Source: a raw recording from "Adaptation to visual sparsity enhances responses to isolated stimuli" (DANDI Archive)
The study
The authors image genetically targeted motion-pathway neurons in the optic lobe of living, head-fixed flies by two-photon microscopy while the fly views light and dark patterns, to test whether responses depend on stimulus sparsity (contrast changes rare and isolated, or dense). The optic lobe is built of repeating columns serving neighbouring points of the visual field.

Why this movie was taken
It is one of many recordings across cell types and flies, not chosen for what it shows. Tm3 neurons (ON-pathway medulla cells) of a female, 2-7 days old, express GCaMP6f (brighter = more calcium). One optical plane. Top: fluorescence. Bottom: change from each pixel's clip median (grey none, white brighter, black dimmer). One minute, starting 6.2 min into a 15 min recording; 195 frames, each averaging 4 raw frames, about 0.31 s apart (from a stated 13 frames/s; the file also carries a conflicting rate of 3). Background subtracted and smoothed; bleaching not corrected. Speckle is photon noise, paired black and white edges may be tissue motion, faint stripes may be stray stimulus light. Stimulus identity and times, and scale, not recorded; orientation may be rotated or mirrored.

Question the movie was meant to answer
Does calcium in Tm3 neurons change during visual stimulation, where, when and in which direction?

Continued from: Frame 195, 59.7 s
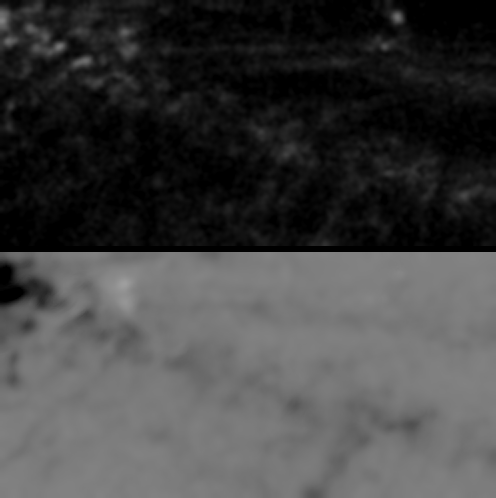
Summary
Tm3 neurons carry the ON signal through the medulla. From other work, brightening silences L1, lifting its glutamate inhibition with help from a GABA pathway, so Tm3 calcium rises (PMC6845231) and it excites T4. Here GCaMP6f shows a band of Tm3 arbors that starts raised (0.0 s) and then fluctuates until about 47 s. Some rises span much of the band within one frame (13.5, 17.2, 34.2 s). Others are local or staggered: the midway arbors more than doubling at 12.6 s, the branched far-end arbor doubling by itself at 19.4 s, the far end alone at 44.9 s, or both ends high while the stretch between weakens at 28.0 s. Between them calcium drains over roughly a second, reaching a floor at 15.1 to 16.0 s. Shared plus column-by-column ON drive probably explains this better than a single wave. In two other Tm3 recordings sites along the arbors rise nearly in unison (correlation about 0.9, against 0.5 here before the low state), so scattered timing is not fixed by the cell type and probably reflects a more local stimulus. From 47.4 s most arbors stay low to 59.7 s, with brief rises at 49.8, 51.1, 53.5, 56.6 and 59.7 s, probably because the stimulus became sparse or paused.

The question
Partly answered. Tm3 calcium clearly changes, rising and falling repeatedly in the dense cluster, the midway arbors and the far-end arbors. The rises at 12.6, 19.4, 34.2 and 44.9 s are the best evidence, because midway or far-end arbors brighten without dark partners. The cluster's stripes come from sideways tissue shift, which moves fibres and cluster together, but its summed signal is almost unchanged when that shift is removed; only focus change still clouds it. Arbors fall to about 40 to 55% of their usual signal at 15.1 to 16.0 s and to about 35 to 45% late in the low state. The thin fibres fall less, by about a sixth and a third, so the arbor decrease is mostly real, but probably a return to rest rather than a response below baseline. Without stimulus identity or times, the movie cannot show that light caused any change, confirm ON polarity, or test sparsity.

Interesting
1. The arbors reach nearly the same floor twice: in the late low state the cluster, midway and branched far-end arbors are only about 10 to 20% below their level at 15.1 to 16.0 s, and the fibres about 17% below. The shared floor is probably resting calcium; the small extra loss, common to fibres and arbors, suggests bleaching, focus drift or stray signal. The floor is fairly secure, the cause of the extra loss uncertain. A recording in darkness with a calcium-insensitive reference would separate these.

2. Midway arbors outlast their neighbours at 36.9 and 43.1 s. Their columns may receive later or repeated drive, or clear calcium more slowly. The persistence is fairly secure, the cause unknown. Identical flashes with receptive-field mapping would distinguish input timing from decay.

3. Arbors on the cluster's fibre side rise at 59.7 s while the main band stays low, and more weakly at 54.5 and 55.4 s; they were also high at 12.6 and 28.0 s with other arbors. They may belong to separately driven columns or another layer. The rises are fairly secure, the identity unknown. Single-cell labelling and local flashes would identify them.

